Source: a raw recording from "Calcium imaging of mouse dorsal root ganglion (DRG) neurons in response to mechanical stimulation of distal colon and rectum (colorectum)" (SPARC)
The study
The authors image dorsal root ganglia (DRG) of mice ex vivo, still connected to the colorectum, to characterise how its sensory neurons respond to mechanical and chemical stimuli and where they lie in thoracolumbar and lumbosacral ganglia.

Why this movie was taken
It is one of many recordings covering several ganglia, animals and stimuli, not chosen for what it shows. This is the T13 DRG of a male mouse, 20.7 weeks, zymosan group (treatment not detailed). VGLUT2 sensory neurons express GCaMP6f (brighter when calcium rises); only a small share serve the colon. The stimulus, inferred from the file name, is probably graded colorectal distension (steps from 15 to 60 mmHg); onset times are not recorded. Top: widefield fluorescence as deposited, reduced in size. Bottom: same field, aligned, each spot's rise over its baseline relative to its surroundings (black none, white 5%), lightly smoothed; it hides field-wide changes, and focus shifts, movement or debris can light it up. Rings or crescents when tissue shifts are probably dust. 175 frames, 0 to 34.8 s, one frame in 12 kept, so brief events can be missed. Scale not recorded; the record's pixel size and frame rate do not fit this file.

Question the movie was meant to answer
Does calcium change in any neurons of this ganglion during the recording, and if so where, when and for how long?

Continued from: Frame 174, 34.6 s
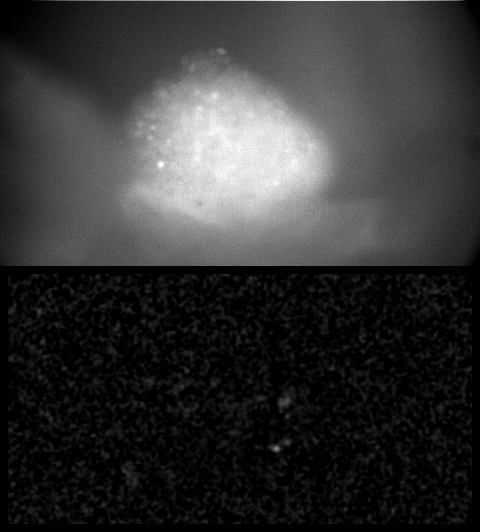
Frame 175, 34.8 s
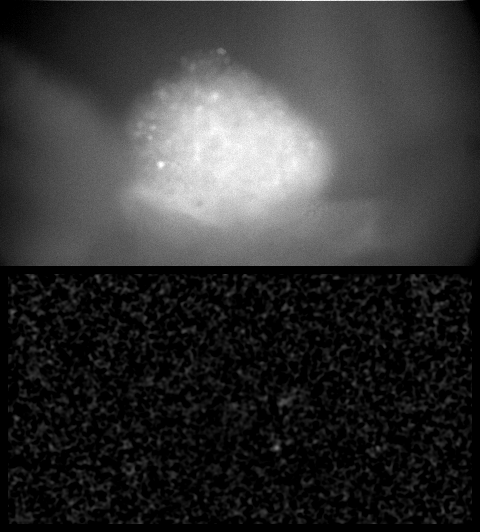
The ganglion ends the recording with most of its visible neurons at or near rest and no new cell clearly joining in. The clearest soma, the lowest on the flank, dims but stays just above background. Its fainter neighbour is lost, and the broad, probably deeper source on the inner flank weakens. These falls fit continuing calcium clearance, but 0.2 s is short for GCaMP6f to decay and background grain rises across the field, so part of the loss may be noise. The brightest raw soma is still unchanged: its centre is at the top of the display scale throughout, but its rim has stayed within about 0.5% on average, supporting steady brightness rather than a response.

Overall, calcium does change in a small set of neurons, on the flanks, in the interior and near the upper margin, in bouts lasting from under a second to several seconds, and many of them fire more than once. Onsets sometimes cluster, near 13 and 31 s, but no more than chance would give, so ongoing independent discharge remains the likelier reading. Distension-driven firing in some of these cells, or zymosan-related excitability, cannot be tested from this recording alone.

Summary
Sensory neurons in the dorsal root ganglion relay peripheral events as spikes. Spikes that reach the soma open calcium channels, GCaMP6f brightens, and clearance dims it over about a second or more. Most visible neurons stayed quiet, while a small set fired in staggered bouts, often the same cells again. An interior soma was already raised at 0.0 s, fired again from 1.2 and 6.2 s, and weakly near 19 s. One flank soma burst near 1.8 and 5.8 s, held a long bout from 7 to 12 s, and fired again near 15 and 22 s. The upper-margin soma fired weakly near 14 s, strongly from about 15.6 s, peaking near 17.4 s, and weakly up to about 26 s. The lowest flank soma burst at 0.4 s, stayed raised with several peaks from 13 to about 27 s, and returned from 32.4 s. An opposite-flank soma peaked near 8, 13.6, 17.8, 22 and 27 s. An inner-flank soma peaked at about 31.6 to 32.0 s. Small, abrupt tissue shifts accompanied this activity.

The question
Yes, calcium very probably changes in roughly fifteen neurons, scattered through the flanks, interior and upper margin, for under a second to about six seconds at a time, longer where bouts merge. The 6.6 s frame shows the interior soma and 17.6 s the upper-margin soma, both also visible raw; 25.2 s shows the lowest flank soma, and 34.8 s a largely quiet ganglion. The compact somata rise by about 4 to 16% in the raw image too, keep the same positions between bouts, and do not follow the tissue shifts. The movie answers where and when clearly for these, but only partly for blurred sources, and the edge patch and flank band are probably movement. Saturation and skipped frames limit amplitudes and brief events, and the seconds rest on an assumed frame rate: at the 100 frames per second published for this kind of preparation, every duration would be 40% shorter (PMC6513768). Without stimulus times, colonic origin and distension responses remain unanswered. No group of five or more somata started together beyond chance, but a response in a few cells could be missed. A recording of the same focal plane during mucosal flow shows a similar number of active spots, about four at a time against five here, so this level of activity is not specific to distension.

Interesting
Several neurons fire, pause for seconds and fire again, out of step with one another. This could be intrinsic bursting, zymosan-related excitability or continuing peripheral input. In another inflammatory model, lidocaine on the nerve silenced most spontaneous ganglion transients, so such firing can begin in the periphery (PMC11017743). I am confident of the repetition, but not of its cause. Recording before and during timed distension, in zymosan and control mice, and blocking nerve conduction between gut and ganglion would separate these.

Beside the upper-margin soma, a companion brightened at 18.6 to 19.0 s, late in that soma's bout. Colonic inflammation is known to increase gap-junction coupling among satellite glia, including those around different neurons (PMC4602093), so coupling is conceivable. But the companion also fired near 8 and 11.6 s without its neighbour's strong burst, so coincidence is likelier. Full-rate recordings could test for repeated fixed lags, and gap-junction blockers for their loss.

The brightest raw soma never showed a matching transient. Its centre is clipped at the top of the raw display, but its unclipped rim is steady to about 0.5% and the rise panel stays dark there. Strong expression, chronically high calcium or damage could explain this; its cause is unknown. Depolarisation with high potassium, a viability dye and a calcium-insensitive reference label would distinguish them.

